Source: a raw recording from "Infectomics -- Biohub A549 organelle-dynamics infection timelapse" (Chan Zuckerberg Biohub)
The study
Live A549 human lung adenocarcinoma cells carrying a fluorescent organelle reporter are filmed in 3D on Mantis, a combined label-free and light-sheet microscope, either uninfected or infected with Zika or dengue virus. The collection was made to follow organelles during infection.

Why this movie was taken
It is one of 12 uninfected control fields (wells B1, B4; no virus or vehicle added), to compare with dengue-infected fields (MOI 5). Top panel: fluorescence, green = TOMM20 (mitochondria), magenta = mCherry viral infection sensor. From general knowledge, not the record, such sensors are anchored in the endoplasmic reticulum and move into the nucleus once cut by the viral protease. Bottom panel: label-free phase of the same field, one plane. 33 frames, 28.3 min apart, from 3.5 to 18.58 h after the other wells were infected (archive's time taken as the first frame); 0.178 µm per pixel. Fluorescence is a projection that may not span the cells' whole depth, shown at gamma 0.7 with fixed contrast; the brightest parts can saturate. Bleaching, drift and focus are uncorrected. Fields of one well may overlap. Nobody chose the recording for what it shows.

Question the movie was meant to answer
Without virus, how do the cells, their mitochondria and the sensor signal look over these 15 h, and what, if anything, changes?

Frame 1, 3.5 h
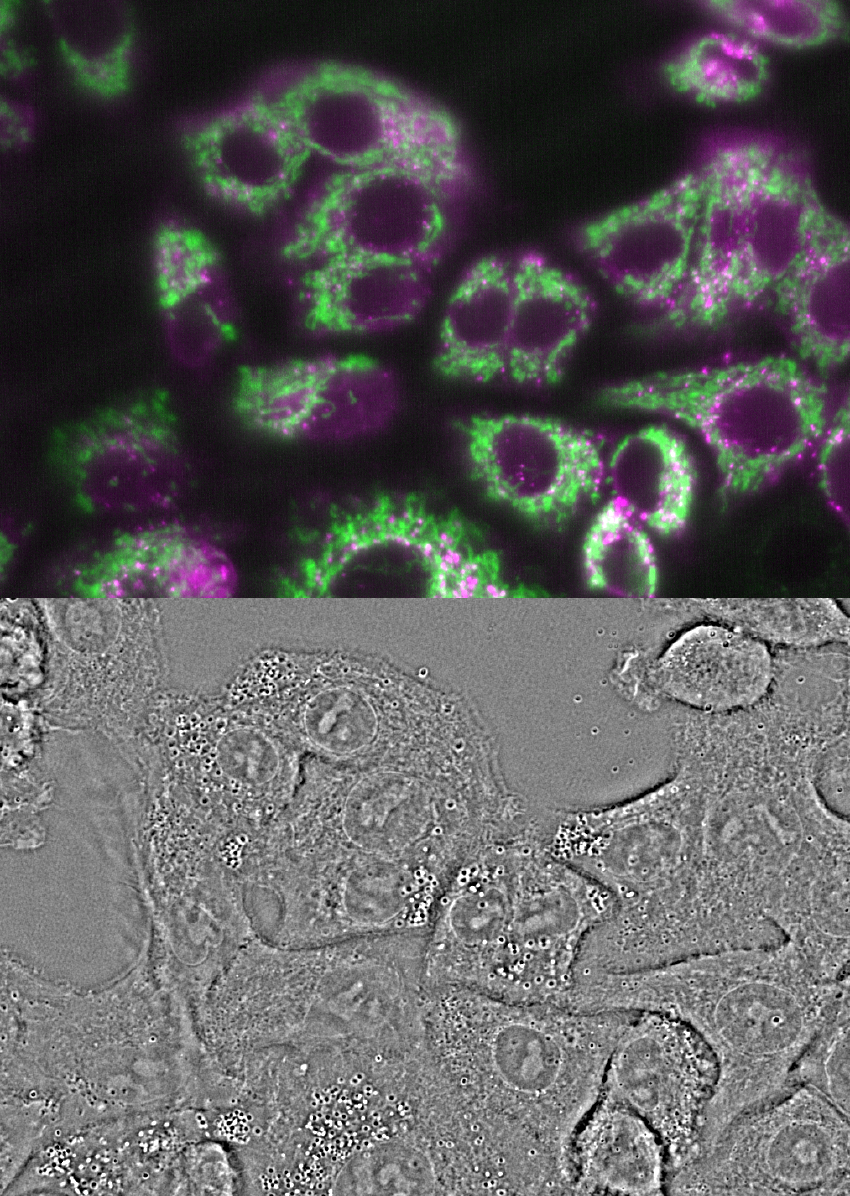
These A549 cells are lung adenocarcinoma epithelial cells, spreading as cohesive islands with bare substrate still open beside them. Their mitochondria, marked by the outer-membrane import receptor TOMM20, constantly move along microtubules, fuse and divide, so network shape reflects both metabolism and stress. The mCherry sensor should stay in the cytoplasm unless a viral protease cuts it; with no virus here, the film asks how much networks, sensor and cell behaviour vary on their own.

At the start most cells look healthy: they are flat, with smooth-edged interphase nuclei and prominent nucleoli. Mitochondria crowd around the nuclei as short tubules and grains, leaving the thin outer cytoplasm seen in phase nearly empty. One cell holds most of its network on one side of its nucleus, and one pair of nuclei sits close together, either a binucleate cell or recent daughters.

The sensor already gives bright perinuclear puncta, probably reporter gathered in lysosomes or aggregates, and a faint haze over many nuclei. Cells lacking the sensor, in another well, show almost none of this haze, so it is mostly reporter; uncut reporter, or ER above and below the nucleus, could produce it without infection. One thick-edged cell at the lower left already holds a broad, bright sensor patch. Clusters of refractile granules are probably lipid droplets or lamellar-body-like vesicles. The compact, thick-edged cells may be loosely attached, stressed, nearing division or freshly divided.

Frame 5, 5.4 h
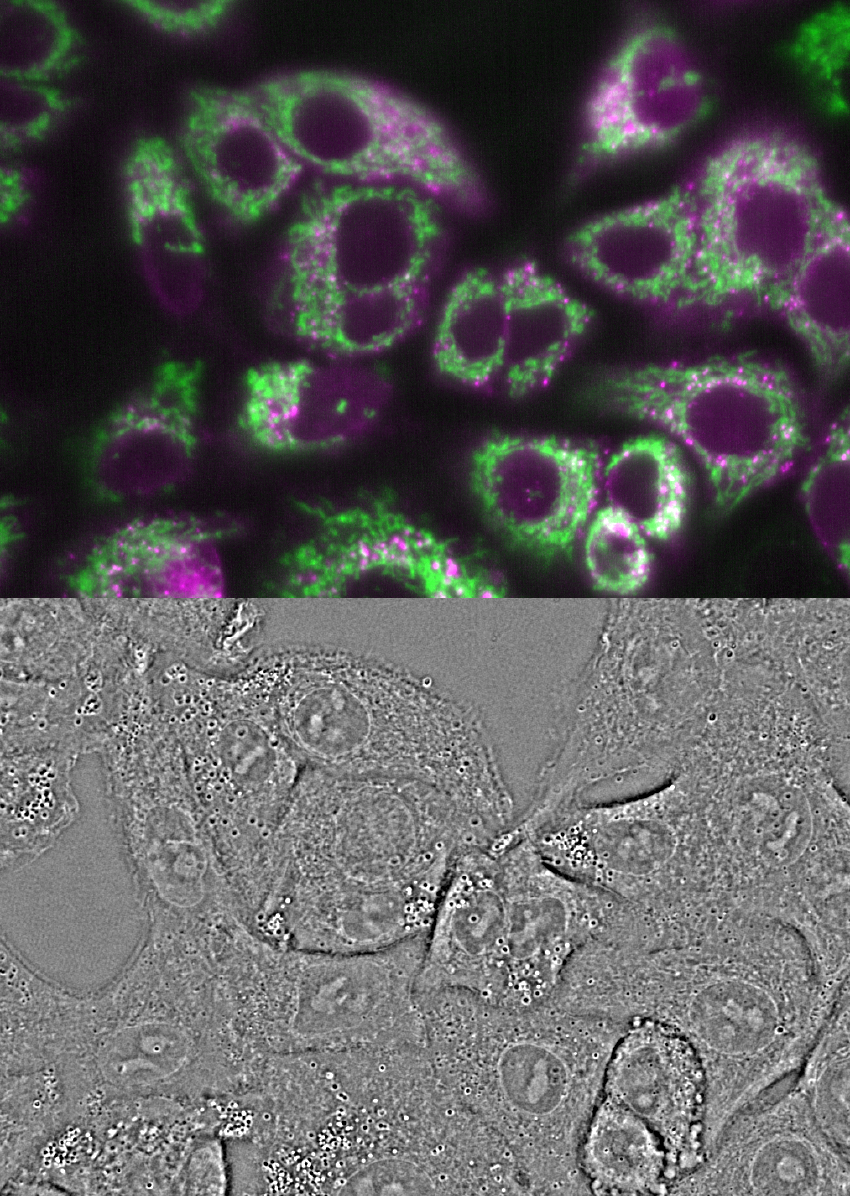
The cells are closing gaps while their mitochondria and sensor stay in the interphase pattern. The compact cell at the edge of the open substrate was not dying: within about an hour it flattened, then pushed a tapering process along the bare edge until it met the neighbouring island by 5.4 h. That is probably actin-driven spreading and migration, and its mitochondria moved with the cell body. It had abutted a second thick cell, and two thick cells pressed together at the left margin likewise flattened by 4.4 h; both pairs could be daughters of divisions just before filming, since rounded daughters re-spread on about this timescale. The thick-edged pair low in the field stays compact, with mitochondria on most sides of both nuclei and bright beads, probably blebs, along the upper cell's edge.

The close-set nuclei noted earlier now look more like two abutting cells than one binucleate cell, because a mitochondria-free cleft with a row of sensor puncta runs between them and has opened at its ends.

In the left island, one large nucleus has become grainy and lost its distinct nucleoli in phase. It may be entering prophase, although a focus change could look similar.

Sensor puncta stay perinuclear and the nuclear haze shows no clear rise, as expected without viral protease.

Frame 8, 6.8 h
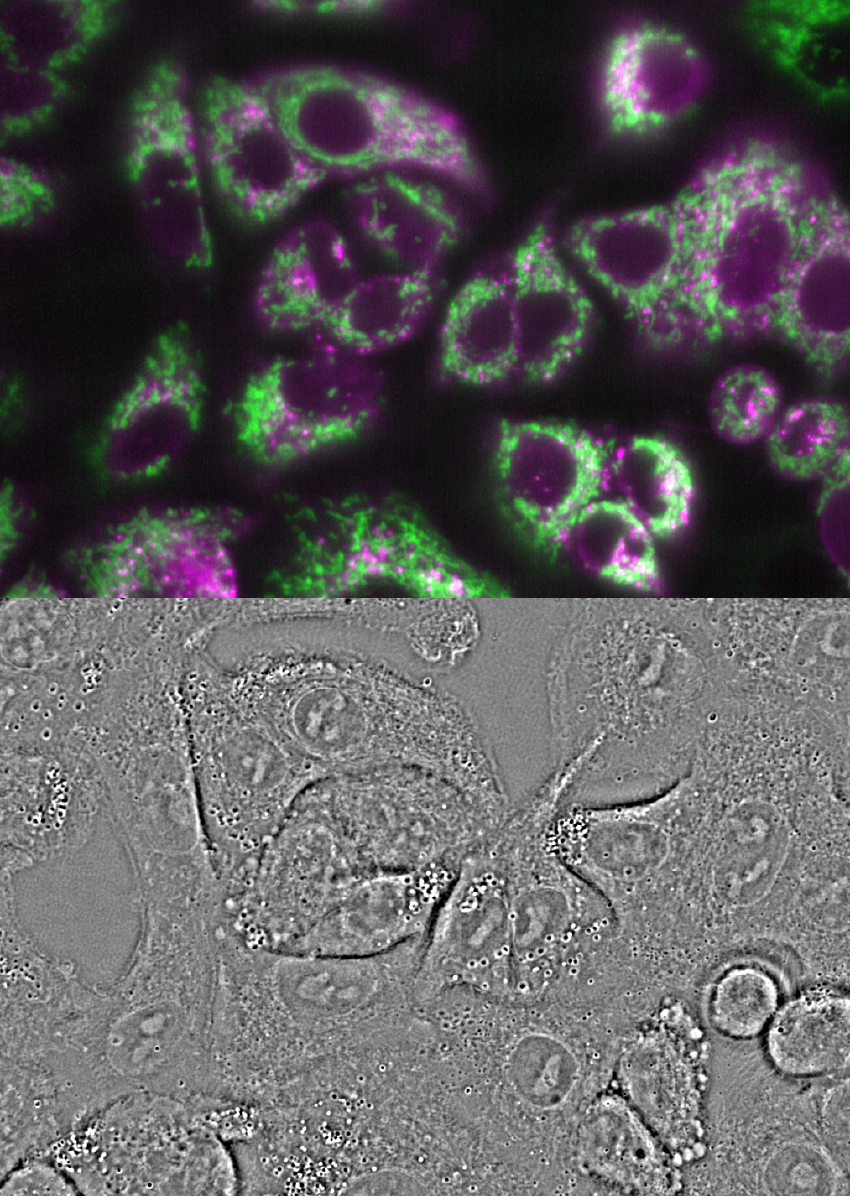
Two cells have probably divided in quick succession, so proliferation continues without virus. The cell with the grainy nucleus was indeed entering mitosis. By 5.9 h it had rounded, leaving thin retraction fibres attached to the substrate, and its mitochondria had come apart into short separate tubules dispersed around a cleared centre, in line with the fission known to accompany mitosis (PMC8595210) though milder than full fragmentation. By 6.3 h two daughters had separated, and by 6.8 h they had flattened back among their neighbours. Their mitochondria are still sparse and uneven.

The broad cell to the right of the compact pair had pulled in and thickened by 6.3 h, and two small round cells, most likely its daughters, lie there at 6.8 h. Sensor puncta gather centrally in these newborn cells, as lysosomes often do near the spindle poles and centrosomes. This is redistribution, not evidence of viral cleavage.

The lower member of the compact pair now looks flatter and its nucleus more open, so it is probably starting to spread. Its first small dark inclusion has appeared, and its mitochondria are drawing to one side of the nucleus. Interphase neighbours keep their perinuclear networks and faint nuclear haze.

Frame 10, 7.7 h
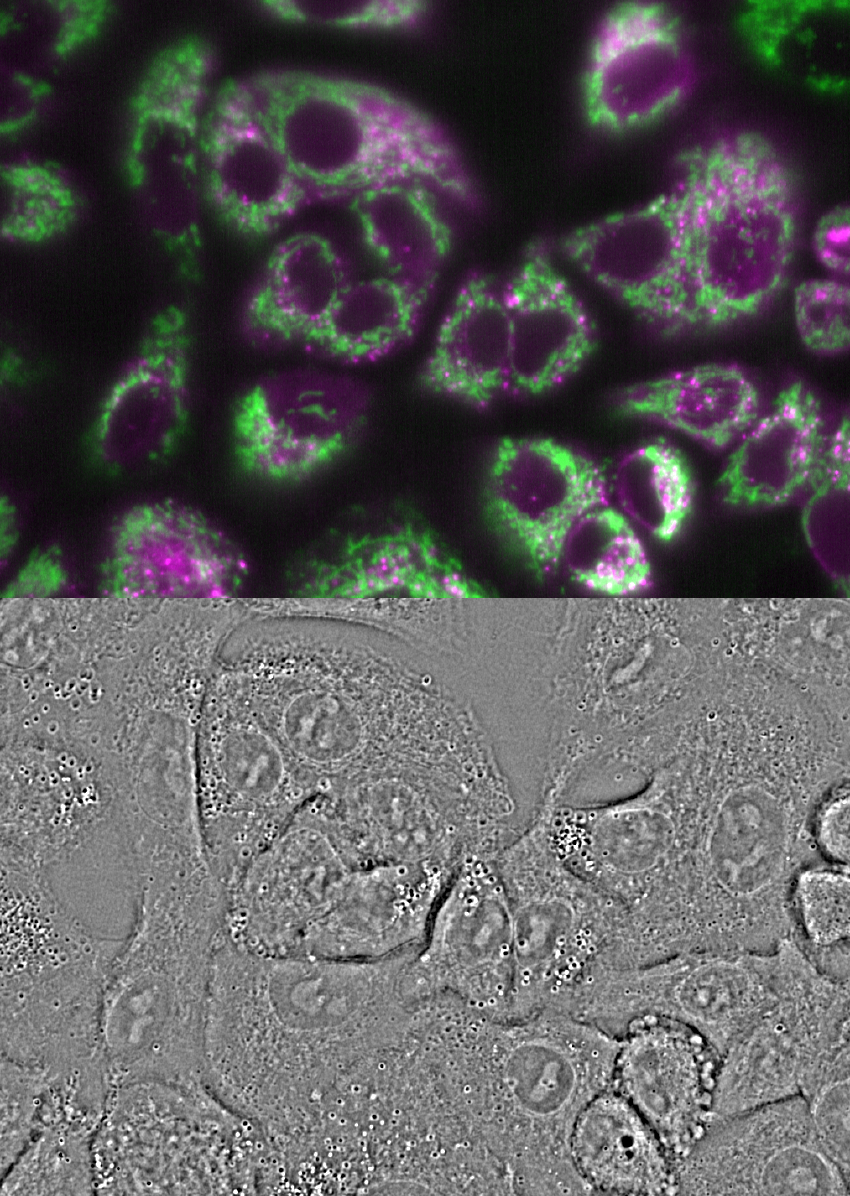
The cells keep proliferating, and the new daughters quickly rebuild an interphase layout. The two round cells seen at 6.8 h were indeed daughters: by 7.3 h they had flattened around clear nuclei, and by 7.7 h they had spread to fill the space, one with a tapering process. Their mitochondria moved from scattered fragments to perinuclear networks, and the central sensor clusters loosened into puncta, probably as microtubules and adhesions re-formed.

At the right margin, a third cell left interphase. It was round by 7.3 h, with mitochondria and sensor displaced from a central band that probably held the chromosomes, and two abutting round cells lie there at 7.7 h.

The left-island daughters now also carry mitochondria more evenly around their nuclei.

The compact pair is thick-edged again, so the lower member's flattening did not last. The pair has also polarised: mitochondria that lay on most sides of both nuclei at 5.4 h are now packed mainly into one-sided caps. Dark inclusions are enlarging in the lower cell. Poor adhesion or stress is possible. Bare gaps keep shrinking, and interphase nuclei show no clear sensor gain.

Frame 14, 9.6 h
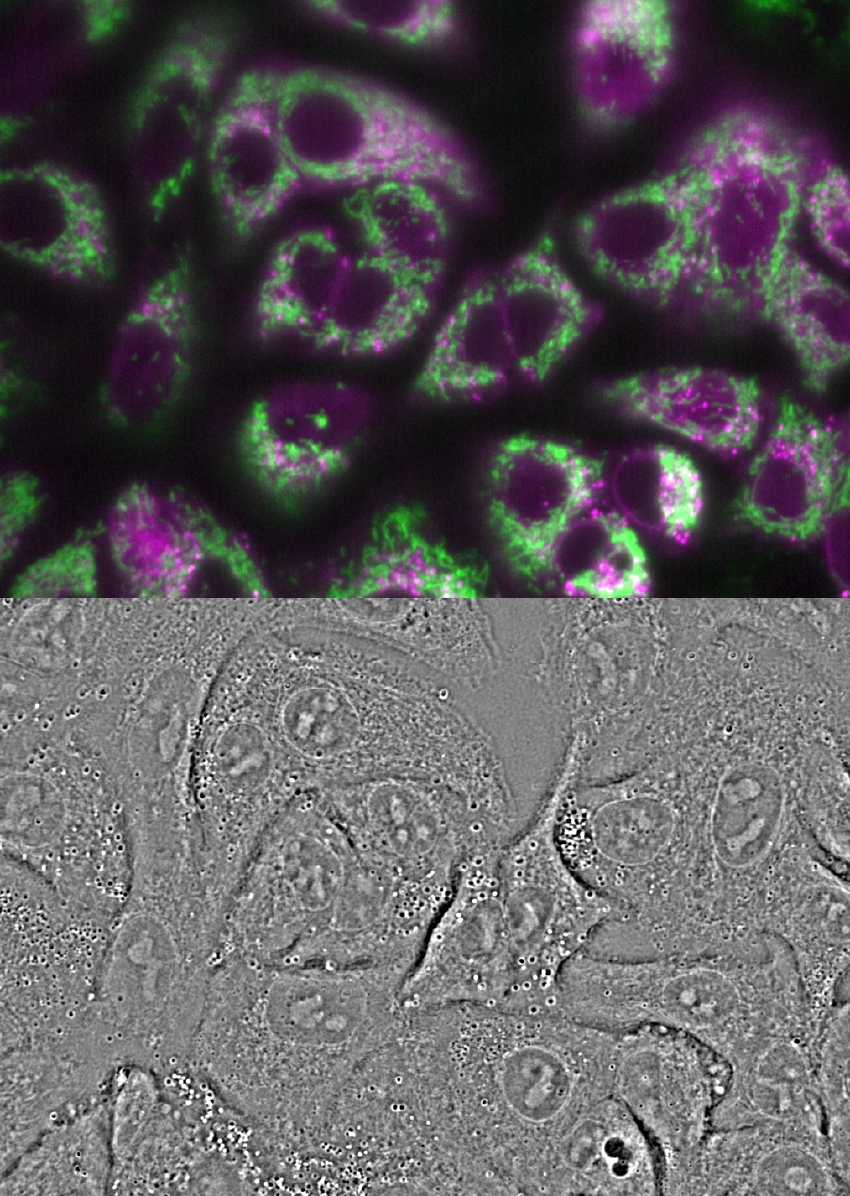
The monolayer is closing around its newest cells. The two round cells at the right margin were indeed daughters: the lower one had flattened by 8.2 h, while the upper stayed thick-edged until about 9.2 h. By 9.6 h the lower one fits against its large-nucleus neighbour, with mitochondria spread around an open nucleus. That repeats the rapid post-mitotic recovery seen earlier, with sisters out of step. The bare patch in the left part of the field was covered by about 8.7 h as bordering cells spread, probably by actin-driven lamellae; the upper gap has only narrowed.

The compact pair has begun to diverge. The upper cell looks flatter in phase and its marginal beads are dwindling, yet its mitochondria remain a dense one-sided cap, so spreading does not by itself restore a perinuclear network. Sensor traces a thin rim around its nucleus, as expected for reporter in the nuclear envelope and ER. In the lower cell, a single dark inclusion has become a growing cluster of about 10 square micrometres, possibly vacuoles or lipid droplets and perhaps a sign of stress, though death is not evident.

Elsewhere, interphase nuclei show no sustained sensor gain.

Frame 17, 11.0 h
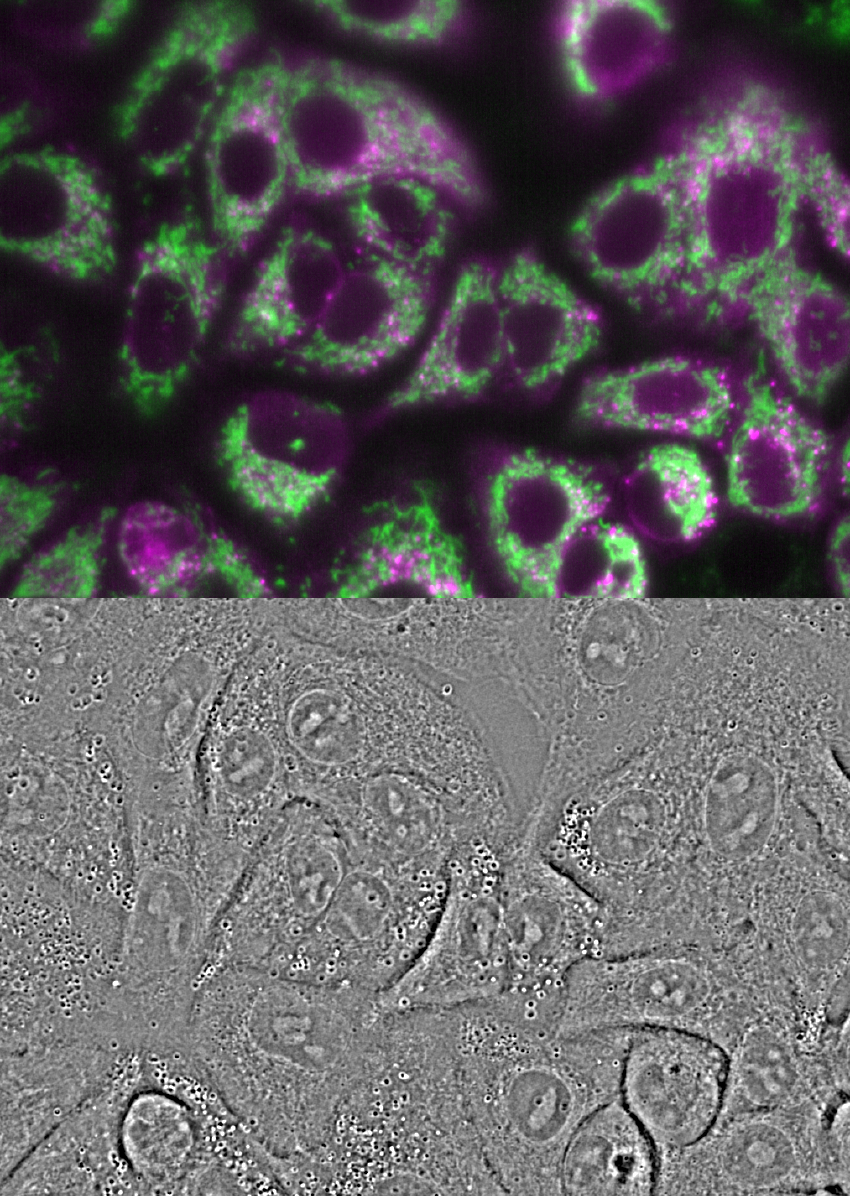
The monolayer is almost sealed, but the compact pair is failing to stay spread. Bordering cells have advanced over the upper gap, closing its top by 11.0 h and leaving only a small wedge of bare substrate, probably through continued lamellar spreading.

The upper member of the pair has drawn back into a rounded, thick-edged cell, so the flattening I noted at 9.6 h was temporary. The bright beads along its edge, probably blebs, were gone by 10.1 h, so they did not mark a dying cell, and its mitochondria stayed capped throughout. In the lower cell, the large dark bodies shrank to one smaller cluster, from about 10 to 4 square micrometres, with a mitochondria-free hole in the network that probably marks it. That fits a vacuole-like compartment emptying or fusing better than irreversible death, though its contents are unknown.

At the lower left, another cell pulled in gradually and was round by 11.0 h, with sensor concentrated centrally. The bright sensor patch was in this area from the start, in what is probably the same cell, so it came before the rounding. The cell may be entering mitosis, but no chromosome plate is visible; detachment is also possible.

Mitochondria now ring several nuclei more clearly, partly perhaps because of a focus shift. Sensor haze over interphase nuclei does not rise.

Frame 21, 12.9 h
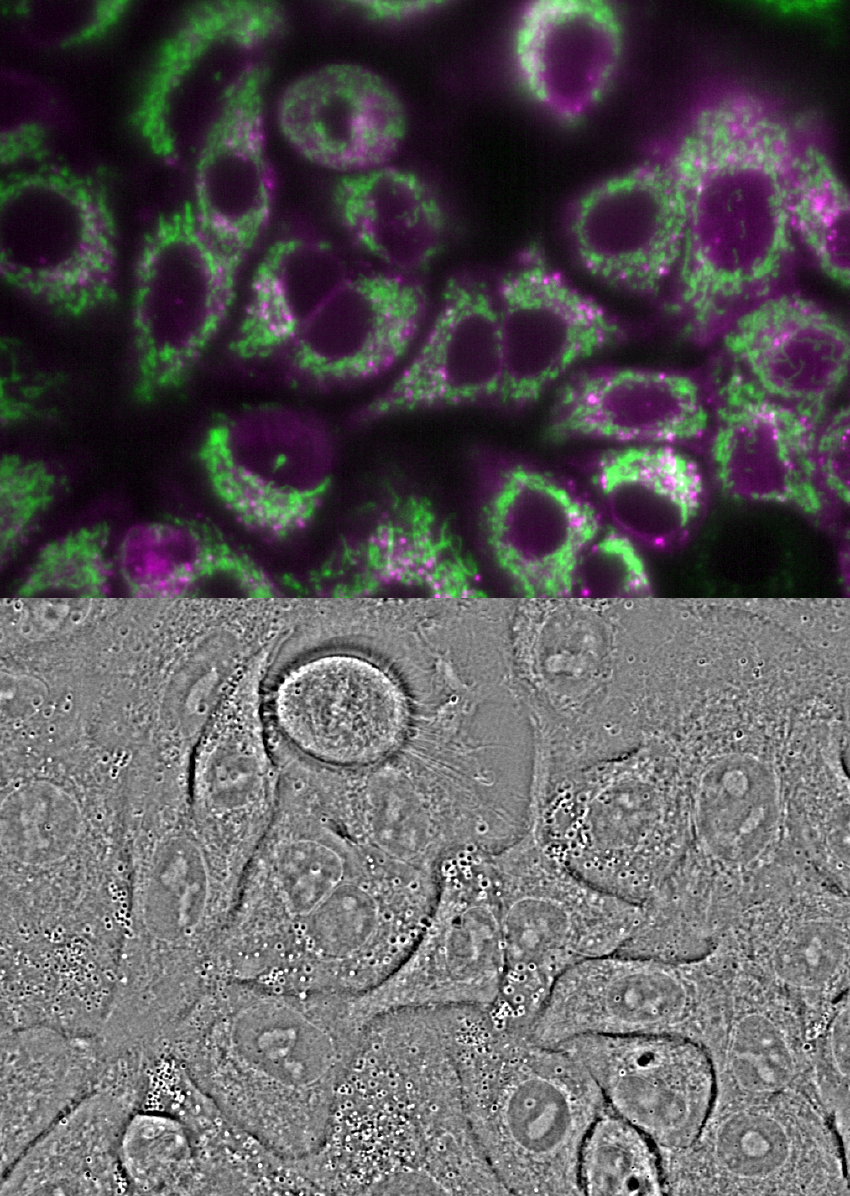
Another large epithelial cell has entered mitosis and let go of much of its spread area, so division continues as the layer seals. This cell, beside the remaining wedge of bare substrate, kept distinct nucleoli until 12.0 h. By 12.5 h its nucleus was grainy and its nucleoli had faded, suggesting prophase, and by 12.9 h it was round, probably through adhesion loss and cortical actomyosin tension. Retraction fibres still tie it to its former footprint. Its mitochondria and sensor now fill the cytoplasm around a small central clearing, probably the chromosomes; separation is not visible.

The lower-left round cell has stayed compact for two hours without dividing, longer than the earlier divisions took, so mitosis now looks unlikely. Its central sensor concentration remains unexplained.

In the compact pair, the upper cell has broadened again but has gained a growing dark inclusion like its partner's. Its mitochondria still cap one side, showing that this asymmetry needs no virus. Interphase nuclei show no sustained sensor gain.

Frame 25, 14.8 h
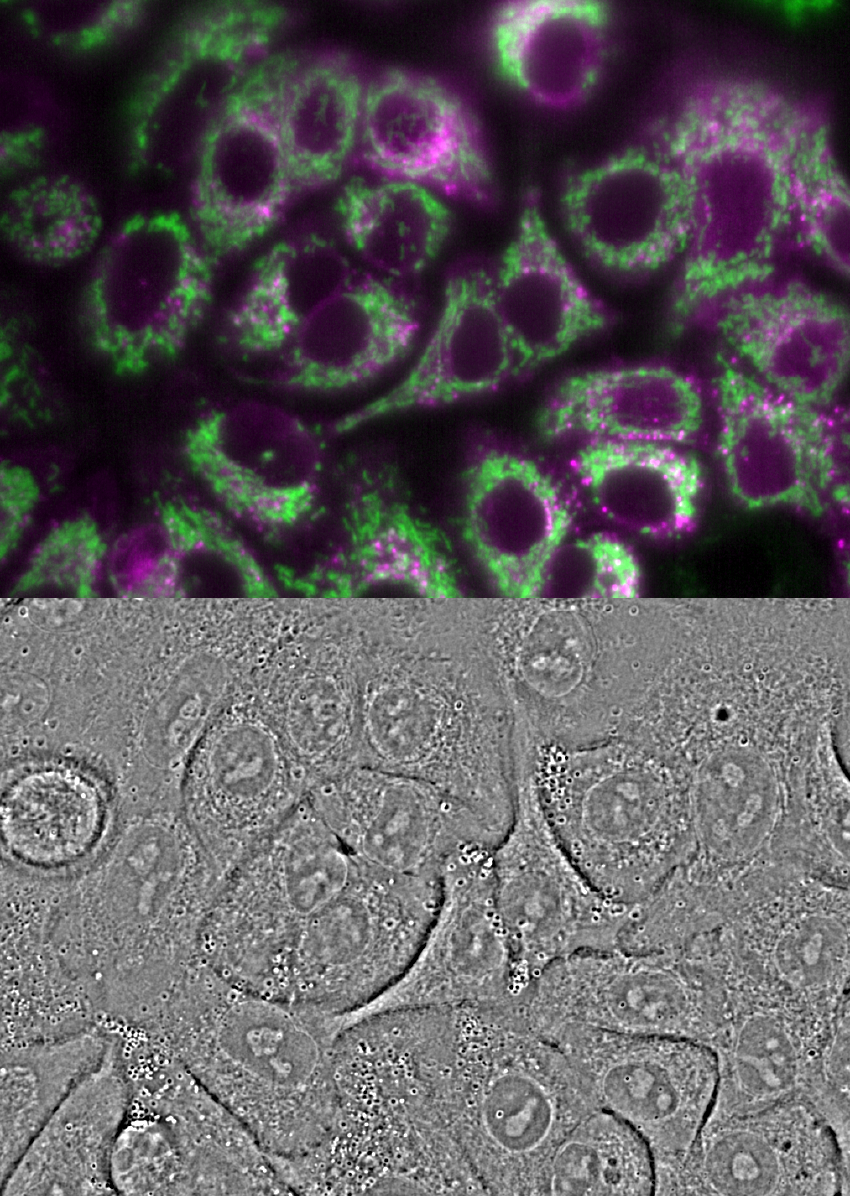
The mitotic cell beside the last bare wedge completed division, and its daughters helped seal the layer. By 13.4 h one daughter was still round while the other was teardrop-shaped, already reaching over the wedge; by 13.9 h both had flattened, and by 14.8 h both show open nuclei with nucleoli and mitochondria spread around them. The wedge-side daughter keeps much brighter juxtanuclear sensor than its sister, about twice the cytoplasmic level. Before rounding, the mother's sensor lay mostly on the wedge side of her nucleus, so unequal inheritance of sensor-bearing membranes is the likeliest explanation; a difference in cell height could add to it, but viral cleavage cannot explain it.

At the left margin, another interphase cell rounded between 14.3 and 14.8 h, its mitochondria scattered as grains, so it has probably entered mitosis.

The compact pair recovered, correcting my view that they were failing to spread. The upper cell's dark inclusion vanished between 13.4 and 13.9 h, within one frame interval, and the lower cell's had shrunk to a faint remnant by 14.8 h. Both flattened, and the upper cell's mitochondrial cap widened around its nucleus, consistent with reversible vacuolation.

The lower-left round cell remains compact and undivided. Interphase nuclei show no sustained sensor gain.

